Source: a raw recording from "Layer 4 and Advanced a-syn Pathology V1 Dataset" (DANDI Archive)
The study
Alpha-synuclein preformed fibrils, which seed Lewy-like aggregates, were injected into mouse primary visual cortex (V1). Neuronal calcium was imaged there in living mice to follow layer 4 activity 3-6 months later and, in another mouse line, at an advanced stage of pathology.

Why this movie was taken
It is one of many recordings in the collection, not chosen for its content. It is a spontaneous activity run in live Scnn1a-Cre:GCaMP8s mouse 1805, 3 months after injection, 480 µm deep. The file does not say whether this mouse got fibrils or was a control. Two-photon imaging shows GCaMP8s, targeted mainly to layer 4 excitatory neurons; it brightens when they fire and does not label aggregates. Left: fluorescence, fixed contrast over a narrow raw range. Right: rise above each pixel's 30th percentile in this clip (dF/F), black 0% to white +50%; fine speckle is noise, embossed edges are tissue motion. The clip is 59.6 s from a longer run (raw frames 667-1266 of 3000, 10 per second), four averaged per frame, so 0.4 s apart and brief events are blurred. Frames were rigidly aligned, smoothed and downsized; bleaching was not corrected. Scale not recorded; orientation may be rotated or mirrored.

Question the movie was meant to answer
What calcium activity, if any, occurs in labelled V1 cells during a spontaneous run, where and when?

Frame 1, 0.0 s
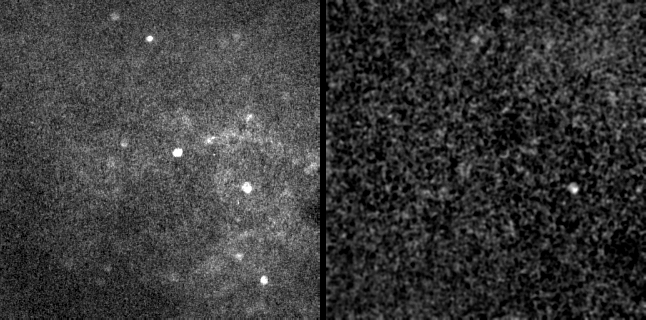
This is a plane of living mouse visual cortex 480 µm down, where Scnn1a-Cre directs GCaMP8s mainly to layer 4 excitatory neurons. These cells receive thalamic input and pass it on through local recurrent connections to layer 2/3. When one spikes, voltage-gated channels admit calcium, GCaMP8s binds it and brightens, then dims as pumps and exchangers clear the ion. With no stimulus in this run, any activity must come from ongoing thalamic and cortical drive. The wider study asks whether seeded alpha-synuclein alters such firing, but this animal's treatment is unknown and aggregates are unlabelled.

At the start the network is mostly quiet. Four compact cell bodies stand out from dim, diffuse signal that probably comes from neuropil and out-of-focus cells, with several fainter spots among them. The patch cell, in the denser labelled region, is about 33% above its own baseline; spikes just before or during this frame could have raised its calcium, though one frame cannot exclude movement. The far cell, well away from that region, is raised more weakly, by about 20%. The central and lower bright cells show no clear rise: their steady brightness could reflect strong expression, high resting calcium or poor health, not current firing. So few bright somata may mean sparse expression, or that most labelled cells are silent and dim at rest.

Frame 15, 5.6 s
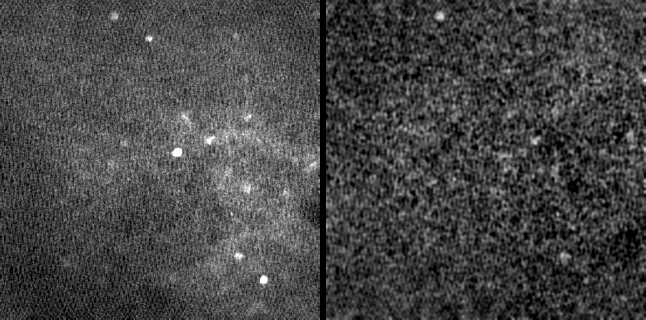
Labelled cells brighten and dim at different moments, but focus shifts may explain much of it. The patch cell loses its signal by 0.8 s, brightens again to about 30% at 2.8 s, and is at baseline by 4.8 s. In mouse V1, GCaMP8s signals halve within about 0.7 s even in the slowest cells reported (PMC10060165), so short spike bursts would fit.

The central cell rises to about 37% at 4.0-4.4 s, but as a crescent like the one at 0.8 s, which indicates movement; its whole soma is raised only at 4.8 s, so a burst there is possible but unproven. The far cell peaks at 3.2 s and has faded by 4.4 s.

A faint outer cell beyond the far cell and the small cell below the dense patch rise together at 0.8 s, fade by 2.8 s while the patch cell is bright, and are raised again from 3.6 s. Such opposite changes in distant cells are what small movements in depth would produce, as somata enter and leave the thin imaging plane.

An elongated structure at the near end of the labelled band, perhaps a soma or process, is strongest at 4.8 s and weaker now. Diffuse signal begins to lift at 5.6 s, while a periodic detector pattern strengthens across the image. No network-wide burst is visible.

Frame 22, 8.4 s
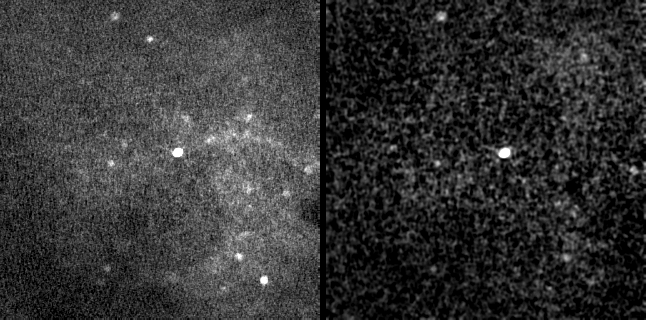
The central cell now gives the strongest signal so far: its calcium has probably risen after a short burst of spikes. A one-sided rise at 7.6 s, which suggests sideways movement, gives way to a rise across the whole cell body at 8.0 s that still holds at 8.4 s. A burst would fit, since calcium entering during spikes raises GCaMP8s signal quickly and outlasts them.

The small cell below the dense patch is raised for longer, by 30-38% from 6.0 to 8.0 s, and weakens at 8.4 s. Repeated firing could sustain that. A small cell on the side of the central cell away from the dense patch rises at 7.2 s, peaks around 8.0 s and is fading by 8.4 s, so the three are not in step.

Diffuse signal reaches about 14% at 6.0 s, stays high until 8.0 s, then halves by 8.4 s just as the central cell brightens. Shared input could load neuropil with calcium, but the opposite timing suggests refocusing, and a periodic detector pattern over these seconds may add to the lift. The faint outer cell returns at 8.0-8.4 s, as a shift in depth would also cause. The elongated structure has faded, most labelled somata do not rise, and no network-wide burst is evident.

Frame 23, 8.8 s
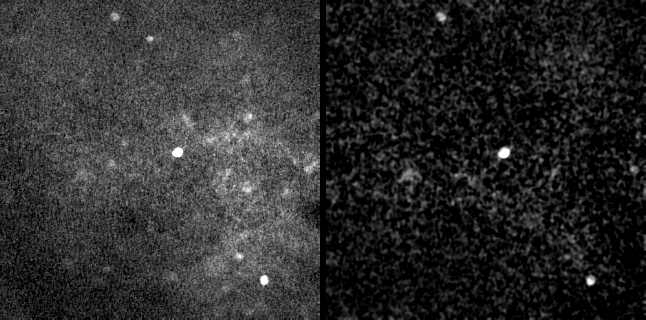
The central cell keeps its calcium high, which strengthens the case for a spike burst. Its whole soma has stayed raised since 8.0 s, with no return of the edge crescent, while several small spots in the lower tissue have faded and the diffuse signal has collapsed. A single depth shift would not easily separate them, though cells at different depths could still respond differently. Because its dF/F is saturated on this display, continued firing cannot be told from slow calcium clearance.

A second bright cell, the farthest below the dense patch, now rises across its soma from near baseline. Brief firing could explain this, but its small neighbour is dimming at the same moment, so movement remains possible and one frame cannot settle it. The faint outer cell at the opposite end of the field stays raised, while the brighter far cell beside it has dropped to its baseline; two neighbours parting like this could be separate activity or somata at different depths. A faint, diffuse rise near the fading small cell could be neuropil or an out-of-focus soma. Most labelled cells remain near baseline, so any activity is sparse.

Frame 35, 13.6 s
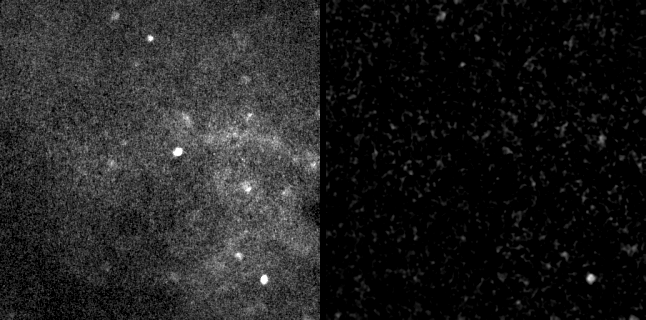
The lower bright cell, farthest below the dense patch, brightens while the tissue itself is moving, so its long rise is weak evidence of firing. It climbs to near display saturation by 10.0-11.2 s, stays high to 12.4 s, and has fallen to about 20% by 13.6 s. The fine neuropil pattern changes from about 9 s and moves back toward its earlier form after 12.5 s, closely in step with the cell's rise and fall, and streaks at the image border show a sideways displacement between 10.4 and 13.2 s. The patch cell, far cell and small cell below the patch all stay dim meanwhile. A soma carried toward best focus as others leave it would do this; a long spike train in one cell could also, since GCaMP8s alone would normally clear sooner.

The central soma dims in steps from 9.6 s and reaches baseline by 11.6 s, then looks dimmer than usual. About two seconds is slow for this sensor after a brief burst, so further spikes or the same displacement probably shaped the decline.

A small soma within the denser labelled region is raised until 11.2 s and fades by about 12.0 s. A second elongated structure, on the far-cell side of the central soma, brightens at 11.2-12.8 s. Both fit the displacement as well as weak firing. Diffuse signal is almost gone by 13.6 s, with no sign of a synchronous burst.

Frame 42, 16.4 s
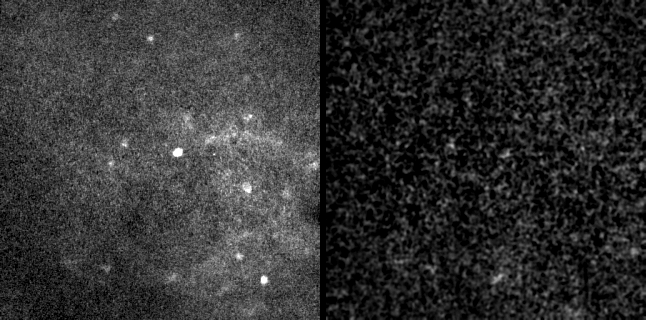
The patch cell is the clearest candidate for new firing. Its calcium signal rises weakly at 14.0 s, is near baseline at 14.4 s, then fills the soma at about 31% from 14.8 to 15.2 s before fading to nothing distinct by 16.4 s. A short burst followed by calcium clearance over about a second would fit. Yet the neuropil pattern is only now returning to its earlier form, and a small soma between this cell and the dark gap lifts with it at 14.8 s, so the cell's return to the focal plane may contribute. The small cell below follows at 15.6 s and also fades; sequential firing is possible, but so is a drifting focal plane.

The lower bright cell completes its long decline: a weak elevation lingers to 16.0 s and is lost by 16.4 s. That decline accompanies the tissue's return, so it need not be calcium clearance.

At 16.4 s the weak background rises across the field while the lower bright and patch somata lose their signal and a few other spots appear. Synchronous neuropil input could lift the background, but opposite changes in the somata favour a depth shift. This is not good evidence for a population burst, and it may have cut the apparent decays short.

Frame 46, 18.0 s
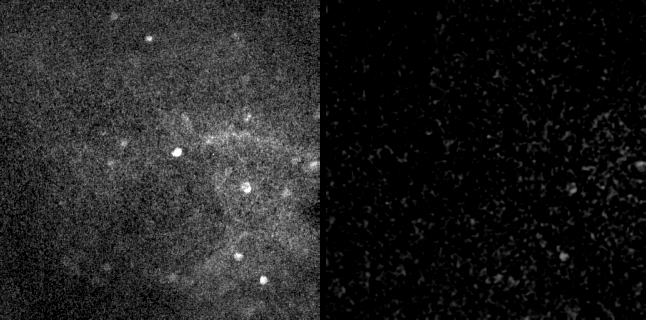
Calcium rises modestly at 18.0 s in three somata, the patch cell, the small cell below it and the tissue-edge spot, just as the diffuse background collapses. The small cell starts weakly at 17.6 s and the other two become distinct only at 18.0 s, so weak staggered firing is possible.

The background stays up through 17.2 s, including in poorly labelled tissue, then drops within 0.8 s, lasting longest around the dense region. Synchronous input could load axons and dendrites with calcium while somata stay below spike threshold, and GCaMP8s could clear that quickly. However, somata faded as the background rose and return as it falls. This mirror-image pattern strengthens the case for tissue moving out of the plane and back, and cautions against calling the patch cell's 15.2 s rise firing.

One dim lower spot stays raised from 16.4 to 17.6 s and weakens by 18.0 s, following the background. The central and lower bright cells show no new whole-soma rise, so there is still no clear population burst.

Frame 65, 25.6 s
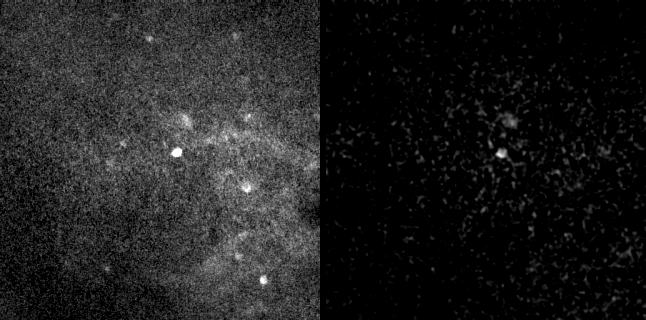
Activity here is still sparse, and the patch cell gives the main event. Its soma is raised from 18.8 to 21.6 s with peaks above 40% at 19.6 and 20.8 s, as two spike bursts or one uneven train would produce. The small cell below it peaks earlier, at 18.8-19.6 s, and fades through 20.4 s. These different time courses are hard to explain by one shared movement, so both probably fire. The far cell is also modestly raised from 19.2 to 21.6 s. The central cell's partial rise at 19.2 s looks edge-like, so displacement probably contributes.

The patch cell then loses its remaining rise within 0.4 s, at 22.0 s. GCaMP8s can clear that fast, but the neuropil pattern begins to change here, and over the next seconds the patch, far and small cells all sink below their usual brightness while the elongated structure beside the central soma strengthens. The imaging plane has probably drifted away from one set of cells and toward another, so silence in the dimmed cells cannot be judged.

Against that drift, the central soma brightens abruptly at 25.2 s, partly as a ring, and stays raised at 25.6 s, while the lower bright cell shows no matching rise. A new burst is plausible, but persistence must test it. No population burst is visible.

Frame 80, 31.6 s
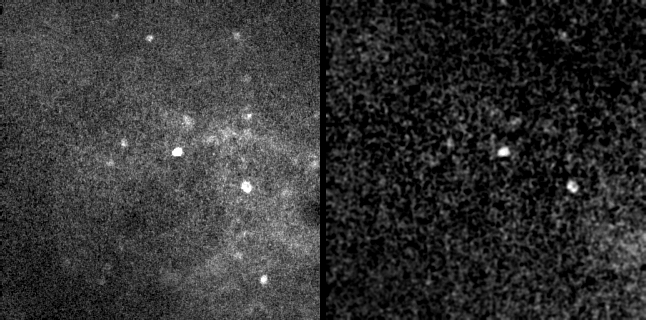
The central and patch cells both load with calcium by 31.6 s, and short spike bursts are plausible in each. The central soma shows an edge crescent at 30.4-30.8 s, so displacement contributes, but its whole body is raised from 31.2 s. The patch cell climbs from 30.8 s to a bright, partly ring-like rise at 31.6 s, as expected if calcium climbs in cytoplasm around a nucleus that largely excludes GCaMP8s. The lower bright cell shows no matching rise.

Diffuse signal builds beside the dark gap from 30.4 s and is widespread by 31.6 s. Unlike at 16.4 s, these somata rise with it, which would fit shared input to neuropil and a few cells, although a depth shift could still produce both.

The central rise at 25.6 s was down to about 10% by 26.0 s. GCaMP8s can clear that fast after a brief burst, so speed does not argue against firing; but streaks at the image border appear from 25.6 s and the tissue stays displaced, so movement may have ended it. The elongated structure, the tissue-edge spot and, weakly, the patch cell brighten between 26.8 and 29.2 s during this displacement, with too little evidence to separate firing from drift.

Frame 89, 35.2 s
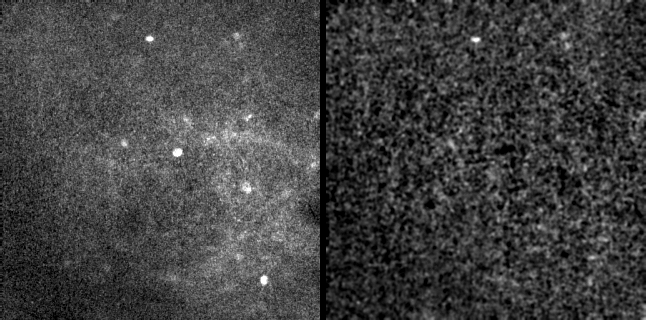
The nearer of the two small cells beside the central soma, on the side away from the dense patch, is the clearest new candidate for firing. Its calcium rises modestly by 32.4 s, fills the soma from 32.8 s, peaks at about 40% at 33.2 s, then falls through 34.0 s to near baseline by 34.4 s, while the background stays low. A short burst or a few spikes followed by pumps and exchangers removing calcium would fit, although a faint spot in the lower tissue appears alongside it, so a depth shift could contribute.

The central soma weakens from 32.4 s and is at baseline by 34.0 s. The neuropil pattern changes little over this decline, so calcium leaving the cell explains it better than earlier ones, with some continued spiking likely at that slow pace. The patch cell loses most of its rise within 0.4 s, at 32.0 s, which GCaMP8s clearance allows, so a brief burst there remains possible.

The far cell and a dim cell near it both rise from 34.0 s, before the background lifts across the field from 34.8 s. By 35.2 s the far cell is flattened, and a dark sliver beside the central soma indicates displacement. None of this is good evidence of firing or a population burst.

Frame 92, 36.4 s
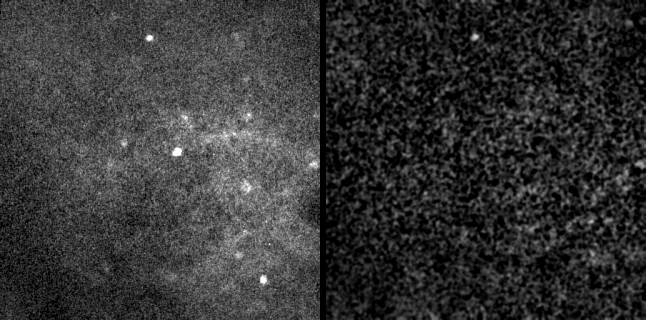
The far cell is the only soma still distinctly raised, and its signal falls gradually: strong and flattened through 35.6 s, rounder by 36.0 s and weaker at 36.4 s. Calcium clearance after a short burst could produce this roughly one-second decline. However, the signal changes outline and shifts slightly toward the soma's outer side as it fades, so displacement probably contributes and firing remains unproven.

The diffuse background falls across the field over the same period. It remains highest in the lower tissue and toward the tissue edge at 35.6 s, and is low almost everywhere by 36.4 s. Neuropil could be clearing calcium after shared input, but a focus change would also fit, since the patch cell's raw signal weakens too.

The central and lower bright somata stay bright without a rise above their own baselines. The tissue-edge spot lifts weakly at 36.4 s, too little to call firing. The labelled network is quiet again, with no population burst.

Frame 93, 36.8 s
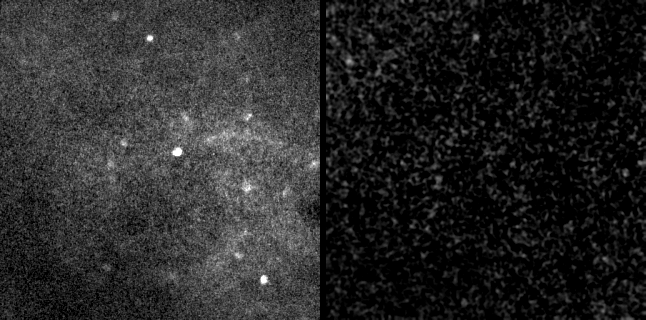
The labelled network settles further into quiet: no soma shows a convincing new calcium rise. The far cell has lost more than half of its 35.6 s peak but is still about 15% above its own baseline and bright in raw fluorescence. Calcium clearance after a short burst, with some remaining calcium or weak continued firing, would allow that, but its earlier change of outline still leaves firing unproven.

Diffuse signal falls sharply within 0.4 s, most strongly through the denser labelled region and less in the sparsely labelled tissue near the far cell. Neuropil there could be losing calcium as shared input ends. However, the labelled band above the patch cell changes shape, and a few dim somata stand out more clearly in the raw signal without comparable dF/F rises, so a depth shift probably explains much of the drop. The tissue-edge spot's weak rise fades, which gives no support for firing there.

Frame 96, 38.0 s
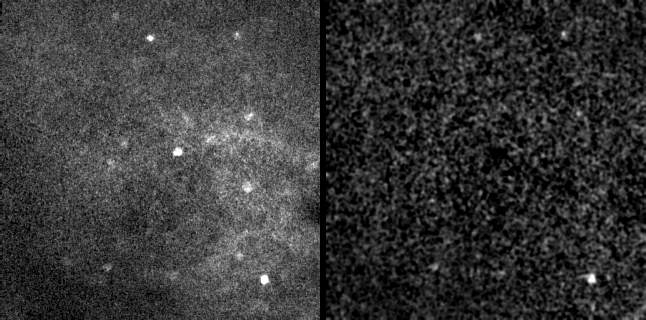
The lower bright cell is now the main candidate for renewed firing. Its calcium signal is absent at 36.8 s, rises across the soma with a slightly dimmer middle at 37.2 s, and strengthens through 37.6 s to about 32% at 38.0 s. Repeated spikes adding calcium faster than pumps remove it could produce this climb. The rise also begins before the background lifts, so shared neuropil signal does not explain it. Yet a sideways extension at 38.0 s suggests some displacement, and this cell's earlier long rise came with tissue movement, so a depth shift is still possible.

The farther of the two small somata beside the central cell, on the side away from the dense patch, rises at 37.2 s and is fading by 37.6 s, too brief to call firing. The diffuse signal then recovers across the field while the central soma turns slightly darker than its own baseline and a dim cell near the far cell sharpens. Shared input could load neuropil, but these opposite changes favour refocusing over a population burst.

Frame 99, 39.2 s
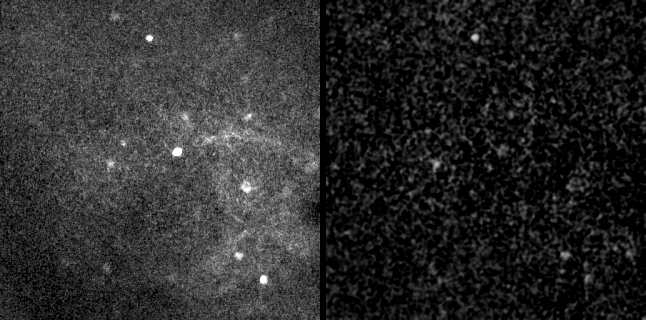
The lower bright cell loses half of its calcium signal within 0.4 s, and movement shapes the loss. Its whole-soma rise at 38.0 s shrinks to a one-sided sliver beside a dark patch at 38.4 s, which indicates displacement, and only a weak rise remains at 38.8 and 39.2 s. GCaMP8s can follow calcium clearance that fast, so a short burst at 37.2-38.0 s is still possible; sustained firing is not supported.

Diffuse signal strengthens around the dense region at 38.4 s, then falls across the field by 39.2 s. As it falls, the farther small cell beside the central soma rises from 38.8 s, the small cell below the patch becomes distinct at 39.2 s, and the central soma recovers from its dip. Staggered weak firing is possible, but this repeats the mirror-image pattern of refocusing. The far cell's rise comes and goes, and the patch cell lifts only faintly; no population burst is visible.

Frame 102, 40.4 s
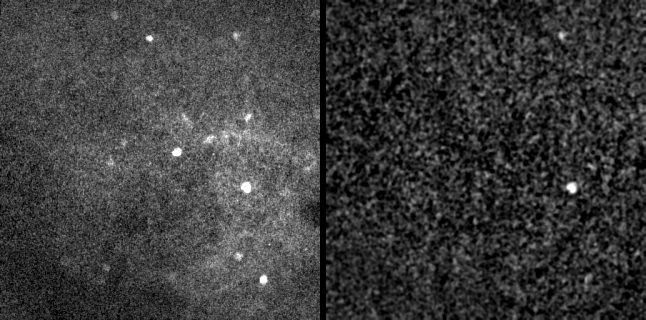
The patch cell has probably fired a burst: its calcium fills the soma abruptly between 39.2 and 39.6 s, stays high at 40.0 s and is strongest at 40.4 s. Spikes continuing to add calcium would explain this hold, whereas a single brief burst should already be fading. The rise begins while the background is still low and survives its sudden lift at 40.4 s, so neither neuropil signal nor the earlier mirror-image refocusing explains it easily. Still, a faint, broad ring at 39.2 s becomes a compact soma, irregular in outline before it rounds up, so movement may contribute.

Its neighbours do not join in. The far cell and the small cells beside the central soma and below the patch lose their weak rises, and the central soma stays at baseline. A dim cell near the far cell lifts modestly at 40.4 s. The simultaneous field-wide background rise could be shared input or a focus change, not evidence of a population burst.

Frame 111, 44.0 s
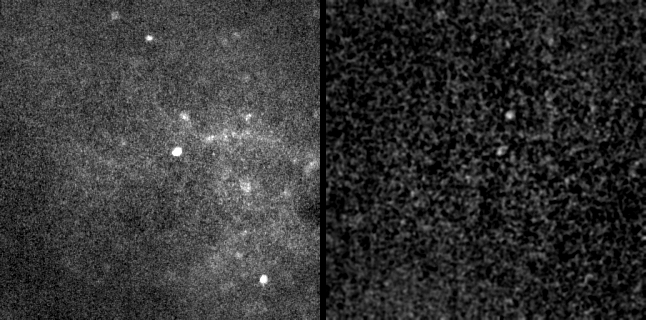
The patch cell reaches its strongest signal yet and then clears, which supports the earlier burst. Its rise dips slightly at 40.8 s, returns to about 50% at 41.2-41.6 s, as renewed spiking would produce, falls through 42.4 s, and is near baseline from 42.8 s. Further spikes ending gradually, followed by calcium removal, would fit that pace. The dim cell near the far cell fades sooner, between 41.6 and 42.0 s, though a shared depth shift could still shape part of the decay.

Several other structures then peak together at 42.8 s: the central soma, the near-end spot of the labelled band, the far cell and the small cell below the patch reach about 20-35% as diffuse signal rises to 11%. The near-end spot had been building since 41.6 s. Shared input to neuropil and a few cells would fit, making this the closest approach to a joint event so far, but the patch cell is falling at the time and a focus change could produce the same picture.

The shared rise breaks up within a second. At 44.0 s the central soma is uneven and off-centre, and the elongated structure beside it becomes a compact, raised spot as the patch cell's raw signal dims further. These opposite changes favour refocusing, and there is no clear population burst.

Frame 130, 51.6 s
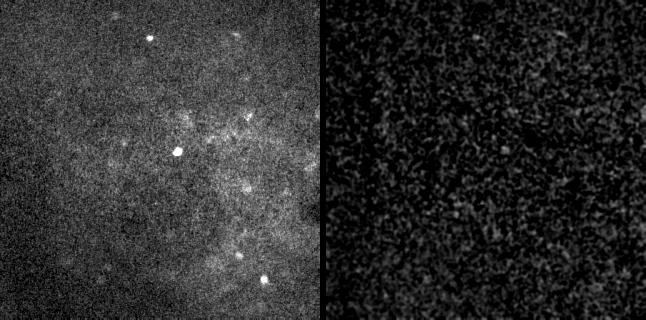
The labelled network stays mostly quiet, with no soma showing a convincing sustained calcium rise. The elongated structure loses its rise by 45.2 s, when the spot at the near end of the labelled band lifts as a short streak; it is strongest at 45.6 s, when the small cell below the patch lifts too, and has largely faded by 46.8 s. Calcium entering a process could explain the streak, but it resembles the refocusing seen before.

The central soma shows only a thin rim along one side at 48.0 and 49.2 s, the signature of displacement, not of calcium filling the cell. The far cell is raised at both times and again at 50.8 s, then weakens, so shared movement may explain it. The patch cell lifts modestly at 48.0 and 50.0 s, and a small soma beyond it, toward the dark gap, lifts at 50.4 s. None persists, so brief firing is only possible. By 51.6 s the patch cell's raw signal is well below its usual level, probably because the soma has slipped out of the imaging plane.

Diffuse signal rises by 46.0 s, stays lifted through 48.0 s and falls by 49.2 s. Changing neuropil input or focus could cause this; no population burst appears.

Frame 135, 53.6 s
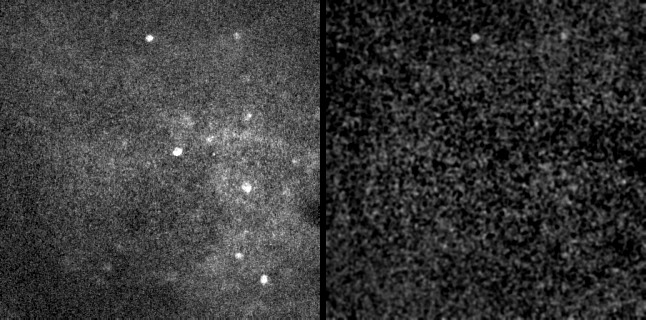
The patch cell is the main candidate for a short spike burst, although part of its brightening is recovery from its dip at 51.6 s. It returns at 52.0 s without a dF/F rise, exceeds baseline at 52.4 s, peaks as a ring at about 31% at 52.8 s, and has little rise left by 53.6 s while still bright. Calcium entering cytoplasm around a poorly labelled nucleus, then being cleared, would fit, but so would the soma passing through best focus.

A structure cut off by the field border, beyond the labelled band, rises at 52.0-52.4 s and fades by 52.8 s. The dim cell near the far cell is strongest at 52.8-53.2 s, and the far cell lifts modestly at 53.6 s. Diffuse signal then rises broadly, from shared neuropil input or refocusing. The central and lower bright somata stay near baseline, so no population burst is evident.

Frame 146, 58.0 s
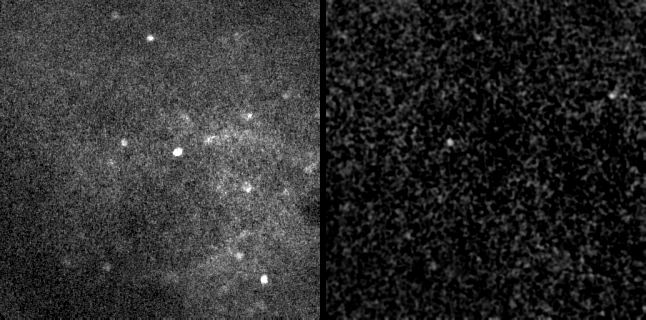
The patch cell probably fires again, twice and more convincingly than at 52.8 s. Its calcium signal climbs from no distinct rise at 54.0 s to about 43% across the soma at 54.4 s, weakens to a partial ring by 55.2 s and is gone by 56.0 s. It then jumps to a similar height at 56.8 s, is weaker at 57.2 s, and is lost by 57.6 s. Two short bursts, each followed by rapid clearance, would fit, and the neuropil pattern changes little. However, the soma's raw signal drops at 56.0 s between them and again at 58.0 s, so movement in depth probably contributes to these swings.

A small soma within the denser labelled region lifts at 55.2-55.6 s, as the border structure beyond the band lifts too. The nearer small cell beside the central soma becomes the new candidate at 58.0 s. Its soma brightens compactly against a low background, much as at 32.8 s but more weakly, and a spot beyond the labelled band appears with it as the patch cell dims, so refocusing could explain all three. The far cell's modest rise weakens by 56.0 s. The central and lower bright somata stay near baseline, with no population burst.

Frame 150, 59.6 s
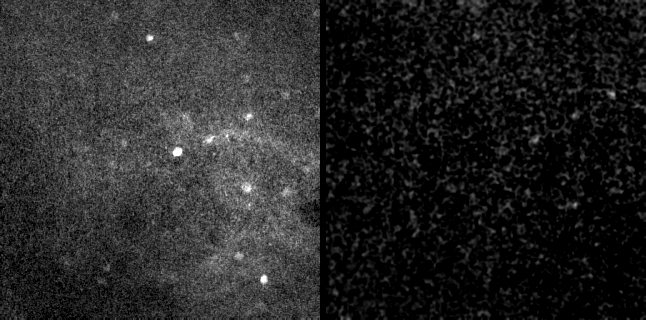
The nearer small cell beside the central soma clears its calcium quickly: its rise holds at 58.4 s, is largely gone by 58.8 s, and its raw signal is faint by 59.6 s. A brief burst fits. The spot beyond the labelled band that appeared with it fades sooner and returns at 59.6 s without it, so one shared depth shift is less likely.

The central soma lifts weakly at 58.8 s, more fully to about 21% at 59.2 s, and falls again by 59.6 s. The near-end spot of the labelled band lifts with it, as shared input or refocusing would produce. The patch cell regains raw brightness without a new rise.

Over the clip, labelled cells show sparse, mostly asynchronous candidate events, best supported in the patch cell near 20, 40, 54 and 57 s and in the central cell near 8 s. The lower bright cell's long rise near 10-12 s went with tissue movement. No clear population burst is evident, and none of this reveals the animal's treatment.

